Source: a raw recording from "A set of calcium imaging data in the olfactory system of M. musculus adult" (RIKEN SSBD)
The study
Two-photon GCaMP imaging of the adult mouse olfactory system (sensory neurons, their axon terminals in glomeruli, mitral/tufted cells), comparing activity during nasal airflow and during odors at several dilutions.

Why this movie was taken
It is one of many odor recordings, not chosen for what it shows. A living, tracheotomized mouse has GCaMP3 (brighter when calcium rises) in mitral/tufted cells of the olfactory bulb; that these are dendrites in glomeruli is inferred. Valeraldehyde 1:100 (inferred from the label) is given for 12 s; onset near 55 s is inferred, not recorded. Artificial sniffing, one cycle per 0.6 s, is also inferred. Both panels show the same 290 x 24 µm strip, 0.66 µm per pixel. Top: fluorescence, lightly smoothed. Bottom: dF/F against the mean of 48-53 s, 4 µm blur: black no change, red +30%, yellow +80%, white +150% or more, blue -25%, cyan -50%. Frames are 0.100 s apart, each the mean of 3 scans, covering 48.0-75.8 s of an 81 s recording. Motion and bleaching are uncorrected, and detector offset is not subtracted.

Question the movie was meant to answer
Does mitral/tufted cell calcium change around the odor exposure or with the sniff cycle, and if so where, when and in which direction?

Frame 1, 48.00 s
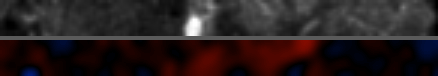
Mitral and tufted cells are the output neurons of the olfactory bulb. Each typically sends an apical dendrite into one glomerulus, where its tuft receives glutamate from sensory axons that share one odorant receptor. Periglomerular and short-axon cells shape that input, so an odor can excite some glomerular outputs and suppress others. Airflow also matters: in other work, sensory neurons respond to the mechanical pull of air as well as to odorants, and mitral/tufted firing often locks to the sniff. GCaMP3 reports the calcium that enters with spikes and synaptic drive, though it is probably too slow to follow each 0.6 s cycle fully. The experiment will probe how valeraldehyde, expected near 55 s, changes this activity.

For now the cells are in their pre-odor state. Dim, textured neuropil, probably interwoven dendritic tufts, fills the strip, with a few thin processes resolved. One compact structure about 10 µm wide is far brighter; it may be a soma or thick dendrite, and its brightness could reflect strong expression as much as high calcium. Calcium in the central neuropil sits modestly above its baseline mean, while elsewhere it is near or slightly below. This could be airflow-driven or spontaneous activity, or noise; one frame cannot separate them.

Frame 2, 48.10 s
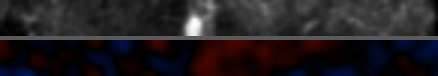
The mitral/tufted cells remain in their pre-odor state, with no clear response over this tenth of a second. Calcium in the central neuropil, beside the very bright structure, still sits slightly above its baseline mean, though the elevation has weakened on the side farther from that structure. Elsewhere the small rises and dips have mostly rearranged, as expected from noise.

That the central elevation outlasts one frame makes pure frame-to-frame noise less likely there. It may be a small calcium signal shared by neighboring dendrites and now subsiding, since GCaMP3 typically takes several hundred milliseconds to dim after calcium entry. A slight tissue shift could also produce it. The interval covers only about a sixth of the inferred sniff cycle, so a link to airflow would need the rise to recur about every 0.6 s.

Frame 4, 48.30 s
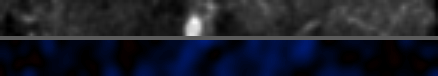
The dendrites in the central neuropil have swung together from slightly raised calcium to slightly below their baseline mean. The rise was largely gone by 48.2 s, and by 48.3 s a shallow dip of about 5% covers nearly all of the same territory, including the very bright structure; the flanks show only weaker, patchy change.

A coordinated fall in the region that was raised suggests a shared drive ebbing, perhaps glutamate release from sensory axons falling within an airflow cycle. High to low in 0.2-0.3 s is about half the inferred 0.6 s sniff, so the timing fits, but one swing is not a rhythm; a rise should return near 48.6 s. Because baseline is an average, the dip need not mean active inhibition: it could be the trough of a fluctuation. The pace is within GCaMP3's reach, since its signal decays in about 220 ms in beating heart cells [PMC4630588]. A small focal shift remains possible, though the processes show no obvious sideways displacement.

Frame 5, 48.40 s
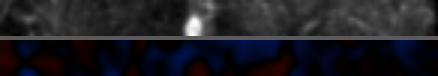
The mitral/tufted dendrites are still in their pre-odor state, and the calcium dip they shared is now lifting. The central neuropil averages only 1-2% below its baseline mean, against about 5% a tenth of a second earlier. An adjoining patch and the lower part of the very bright structure are already slightly above it, so roughly a quarter of the territory has crossed back.

The mixed pattern is what a shared recovery looks like as it passes through baseline, when photon noise decides which patches appear raised or lowered. If one glomerulus's sensory input is returning, its intermingled tufts should soon rise together, since they share that input and are coupled by glutamate spillover and gap junctions. One frame cannot prove this, and slight tissue movement could add to the patchiness. A broad rise near 48.6 s would support sniff locking; continued disorder would favor noise.

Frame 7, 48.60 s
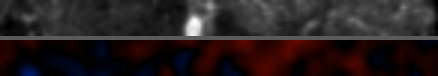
The dendrites in the central neuropil, on one side of the very bright structure, have raised their calcium together, the return that sniff locking predicted. By 48.5 s nearly all of the patch that had dipped is above its baseline mean, and the rise is sustained at 48.6 s, reaching patchily toward the far flank. It stays small, averaging 5-7% and about 10% at its strongest, while neuropil on the structure's other side remains mixed.

Persistence over two frames across some 70-80 µm suggests tufts sharing one input, since the median mouse glomerulus is about 78 µm across [PMC12686850]. Airflow probably makes sensory axons release glutamate in pulses, depolarizing these tufts and admitting calcium. High, low and high again over about 0.6 s matches one inferred sniff, but one recurrence is not a rhythm. The bright structure's dimmer near edge hints at slight movement, so a focal shift remains possible; the next test is a dip near 48.9-49.0 s.

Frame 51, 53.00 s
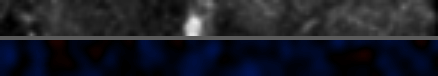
The mitral/tufted dendrites are still in their pre-odor state, and their central calcium fluctuation is now clearly a rhythm. The neuropil that was raised at 48.6 s peaked again about every 0.6 s, near 49.2, 49.8, 50.4, 51.0, 51.6, 52.2 and 52.8 s, with a trough between each pair, and by 53.0 s is slightly below baseline. Averaged over the patch, peaks reach about 2-8% above baseline and troughs 4-9% below. Seven successive returns at the inferred sniff interval strongly support sniff locking.

Neuropil on either flank hardly follows the swing, which argues against a uniform change in detection, although the very bright structure does join in. Probably one glomerulus's sensory axons respond to each airflow pulse and drive the tufts they share, while neighboring inputs are weaker. The tissue slid by about 1 µm near 51.1-51.8 s and drifted back, yet the rhythm kept its timing, so that slow movement did not create it; a tiny focal wobble at the sniff rate is still possible. With no lasting calcium rise or fall before the odor, a valeraldehyde response must exceed or outlast this swing.

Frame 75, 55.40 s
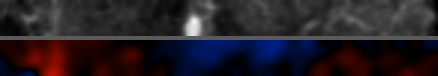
Mitral/tufted dendrites near one end of the strip, on the darker side of the very bright structure, have probably begun responding to valeraldehyde. Their calcium stayed near baseline through 55.3 s, then jumped within 0.1 s by roughly 20% at its strongest, along a thin process that stands out more clearly and in patchy neuropil beside it. Sensory axons there may have released enough glutamate to make the tufts fire, letting calcium in through voltage-gated and glutamate-gated channels. The true delay is unknown, because the onset near 55 s was itself inferred from signals like this one, and one frame cannot show that the rise lasts.

The central neuropil dipped at 54.8-54.9 s, recovered by 55.2 s and dips again now, about one inferred sniff later, so this dip continues the pre-odor rhythm and need not be odor-driven inhibition. The far flank rose by about 5% at 54.9 s and then drifted back toward baseline without a second cycle, so it offers no support for a cyclic focal shift. The new rise was absent in the earlier dip, so cyclic movement alone explains it poorly.

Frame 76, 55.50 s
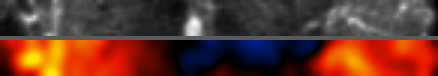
Mitral/tufted dendrites at both ends of the strip are now taking up calcium strongly, while the central neuropil is not. The first-responding end has gone from roughly 20% at its strongest to 40-80%, and the opposite end from a faint elevation to about 30-60%. Neither jump resembles the 5-10% pre-odor swings, and the processes brighten in place, so a focal shift is now a poor main explanation; this supports the 55.40 s reading of an odor response.

The two rising territories, each some 80-90 µm wide, are probably separate glomeruli whose sensory axons carry receptors sensitive to valeraldehyde. Within each, tufts rise broadly together, as shared glutamate input and dendritic coupling would predict, with thin processes standing out. The second end lags by 0.1 s at most, perhaps only from a weaker start.

The central neuropil stays slightly below baseline, no deeper than its earlier dips. Its receptors may be insensitive to this odor; lateral inhibition through interneurons is possible but unproven.

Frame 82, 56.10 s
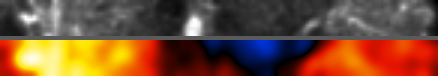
The mitral/tufted dendrites are answering valeraldehyde in pulses, with different time courses at the two ends. Calcium at both ends climbed to a peak around 55.6-55.7 s, then fell until 56.0 s as glutamate release probably waned and GCaMP3 decayed. At 56.1 s the first-responding end surges again, to about 150% at its strongest, while the far end has sunk from roughly 80-100% to 30-50% and barely turns upward. The first end's two surges are about 0.6-0.7 s apart, which fits sniff-paced odor delivery. The far glomerulus may be driven later in each cycle, or its axons may release less after the first pulse; the next peaks should tell.

The central neuropil eased near 55.7 s, as its pre-odor rhythm predicts, but its deepest part never regained baseline and is now about 20% below. This is deeper and longer than its pre-odor dips, so the suppression I called unproven gains weight. Periglomerular or short-axon inhibition could cause it, as could less glutamate from its own sensory axons, or a focal shift.

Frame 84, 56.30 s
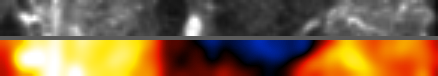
The glomerular tufts at both ends are now rising together in a second calcium pulse, which supports sniff-paced drive by valeraldehyde. The first-responding end keeps climbing, with 150% or more spreading along its thick processes and roughly 80-110% across the neuropil. The far end, barely turning at 56.1 s, jumps by 56.2 s to about 50-60% broadly and 80% along its own slanting process, then nearly levels off.

The far end's second rise trails the first end's by only about 0.05 s at half height, and both peak at 56.3 s; their first rises were simultaneous within about 0.02 s. A constant delay in its drive is therefore unlikely, although a small lag may be emerging. Its pulse is smaller than its first, so weaker release looks more important, perhaps through adaptation or feedback inhibition of the sensory axons, as known from other work.

The central neuropil stays suppressed, but its deepest part eases slightly, from about 20% to nearer 17% below baseline. Any inhibition is not deepening with the neighbors' new pulse.

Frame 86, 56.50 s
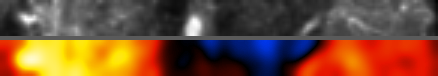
Glutamate drive to both odor-excited glomeruli is probably waning after the second pulse, letting calcium be cleared from the tufts. Both ends dim steadily from 56.3 s: the first-responding end drops from 150% or more to roughly 110-135% along its brightest process, and the far end from 50-60% to 30-45% across most of its neuropil. The far end loses proportionally more by 56.5 s, so its drive looks briefer as well as weaker. The first end may keep receiving input longer, or hold more calcium for GCaMP3 to report.

The central neuropil meanwhile sinks again, its deepest part from about 17% to nearer 23% below baseline, and the dip widens. My 56.30 s remark about non-deepening inhibition therefore held only briefly. Inhibition lagging the neighbors' pulse could do this, but the pre-odor dips, about one sniff apart, also predict a trough near 56.6 s. A sniff-paced swing, neural or focal, may be riding on the sustained suppression.

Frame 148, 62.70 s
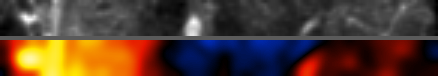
The two odor-excited glomeruli have diverged: tufts at the first-responding end still answer each inferred sniff strongly, while the far end responds only weakly, although valeraldehyde should still be flowing. The first end falls from its 62.2-62.3 s peak to about 30-45% across its neuropil at 62.5-62.6 s, then jumps to roughly 50-65% by 62.7 s. Even its peak is below the early pulses. Most of the far end still pulses at the sniff rate but reaches only about 10-20% near 62.3 s, against 50-60% at 56.2-56.3 s; the slanting process at its inner edge stays near 30%.

Receptor adaptation, or adaptation within the bulb, could have weakened the far response more. Bleaching alone would not fade one end so selectively.

Central suppression persists despite the far end's decline, so it does not need strong output there. The central rhythm has also shrunk to less than half its pre-odor size, as if odor had removed much of an airflow drive; constant breathing movement would not shrink. The very bright structure fell below baseline between about 60 and 61.5 s as the tissue shifted by under 1 µm, so displacement probably contributes to its dimming.

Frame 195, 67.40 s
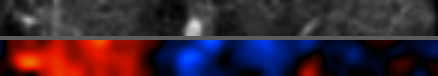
Valeraldehyde drove regular calcium pulses in the first-responding glomerulus through this interval, and its tufts are now clearing the last one. Each sniff still lifted their neuropil to roughly 70-80% until about 66.5 s, much as at 62.8 s, so this input held up well through the exposure. The pulse at 67.0 s was smaller, rising from about 40% at 66.8 s to nearly 60%, and calcium then fell to about 25% by 67.4 s. One inferred sniff after 66.8 s, the tufts are dimmer than they were then and not yet rising. The odor should end near 67 s, so sensory drive may be ending, but a late or weaker pulse is equally possible until the next few frames.

The far glomerulus still pulsed with each sniff, by about 10%, but now hovers around baseline; only the slanting process at its inner edge stays near 20-30%.

Central suppression persists. The very bright structure eased to about 10% below baseline at 67.0 s, then sank to nearly 30% at its deepest. Its swing trails the excited tufts by about 0.1 s, which fits a shared sniff rhythm better than inhibition tracking each neighboring pulse. The tissue also shifted by about 1 µm in this last second, which probably deepened the structure's fall.

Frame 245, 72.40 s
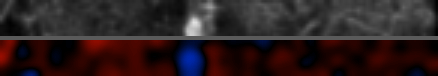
The bulb's output has returned nearly to its pre-odor state, and the central neuropil did so first. Its suppression ended abruptly: between 67.5 and 67.8 s it rose from about 10% below baseline to 10% above, and it then swung strongly at the sniff rate, briefly overshooting at 68.3 s. Bleaching cannot reverse like this, and so fast a release fits the end of odor-linked inhibition, or the return of an airflow drive that odor had displaced.

The first-responding glomerulus recovered more slowly. Its tufts kept producing fading sniff-paced pulses, about 30% at 68.0 s, 25% at 68.6 s and 8% at 72.2-72.3 s. These come about 0.15 s earlier in each cycle than the odor-driven pulses did, nearly opposite to the central swing. Residual odorant or a rebound could drive them. The slanting process at the far end's inner edge has nearly recovered too.

The very bright structure returned to baseline or above at 68.3-69.6 s, then dropped within 0.2 s at 69.7-69.8 s and remains roughly 10-20% below. Both steps coincide with tissue shifts of about 1 µm or less, so displacement, more than lasting inhibition, probably explains its separate behavior.

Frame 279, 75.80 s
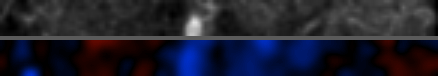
The olfactory bulb output has returned to its airflow-only state, with weak cyclic fluctuations and no odor-sized response left about 9 s after the probable end of valeraldehyde. The central neuropil starts slightly low at 75.2 s, recovers to near baseline by 75.5-75.6 s, then falls to 10-20% below by 75.8 s, one inferred sniff after the earlier dip. The same swing before and after odor suggests that airflow, rather than valeraldehyde, paces it.

The tissue itself moved in this interval: it slid by about 3 µm from 72.7 s, held near its farthest point until 74.4 s and snapped back by about 74.7 s. The very bright structure's apparent calcium jump of up to 40-50% along one edge, with a drop along the other, belongs to that displacement and not to spiking. The central rhythm continued through it, so slow movement does not generate that rhythm.

The bright structure now swings with the central neuropil, coming within about 5% of baseline at 75.5 s before sinking to nearly 20% below. The first-responding glomerulus is weakly raised at 75.2-75.4 s and fades as the center recovers, still nearly opposite in phase; a faint airflow drive or residual odor could cause this.

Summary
Mitral and tufted cells collect glutamate from sensory axons in glomeruli, while local interneurons can suppress them. Before odor (48.0-55.3 s), the central neuropil swung about 5-10% either side of baseline, peaking every 0.6 s. From 55.4-55.5 s, tufts in two territories, probably separate glomeruli, took up calcium. The first-responding end exceeded 150% in places near 56.3 s and pulsed every 0.6 s until about 67 s, at a lower level after the first few pulses. The far end peaked at 80-100% near 55.6-55.7 s, but by 62.3 s most of it reached only 10-20%, still in small sniff-paced pulses. Adaptation in the nose or in the bulb could explain this. The central neuropil fell below baseline, by about 8% on average and 20-25% at its deepest moments and places, and its rhythm shrank to less than half. At 67.5-67.8 s it rebounded abruptly and its rhythm returned. The first end faded through weak pulses until about 72 s. By 75.8 s only small central swings remained.

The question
Yes for both, with different strength. Calcium rises at both ends from 55.4-55.5 s and falls in the center; the first end's rise persists through the exposure, while the far end's largely fades. During odor, both ends pulse at the inferred sniff rate. Without odor, the central swing also repeats every 0.6 s, before and after exposure, and three other recordings of this field with the same odor show the same rhythm, its reduction during odor and its rebound. Slow tissue shifts of 1-3 µm (near 51, 67-70 and 73-74.5 s) altered the very bright structure most, so its changes are poor evidence of calcium. A tiny sniff-rate focal wobble cannot be excluded. Without odor-valve or airflow records, delay and true phase remain uncertain, and the 55 s onset was itself inferred from the signals.

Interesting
1. The neuropil with the clearest airflow rhythm is the one that odor suppresses: its level and its rhythm both drop, then return within about 0.3 s at odor's end. Movement alone would not stop and start with odor. Interneurons may silence it, or its sensory axons may release less glutamate; in other work, suppressed mitral/tufted calcium was nearly always matched by reduced glutamate signals, giving little evidence for lateral inhibition [PMC8059884]. I am fairly confident of the suppression, not of its cause. Image a glutamate sensor and calcium together, with GABA receptor blockers.

2. The far end largely fades while the first end persists, yet the slanting process at the far end's inner edge stays near 20-30% until 67.4 s and may belong to another glomerulus. Other studies place adaptation in the bulb's output while input stays stable [PMC8474650], or in the sensory neurons [PMC4585128]. I am confident of the divergence, less so of its site. Image the sensory terminals and vary the concentration.

3. The first end's fading pulses after odor come about 0.15 s earlier in the sniff than its odor-driven pulses, nearly opposite to the central swing, and the other three recordings agree. Residual odorant, rebound excitation or a different airflow drive could shift the phase. Confidence is moderate, since the pulses are small. The two ends' onsets, by contrast, are simultaneous within about 0.02 s, with the far end lagging by only about 0.06 s in later pulses. Test with faster imaging aligned to measured airflow, across dilutions.

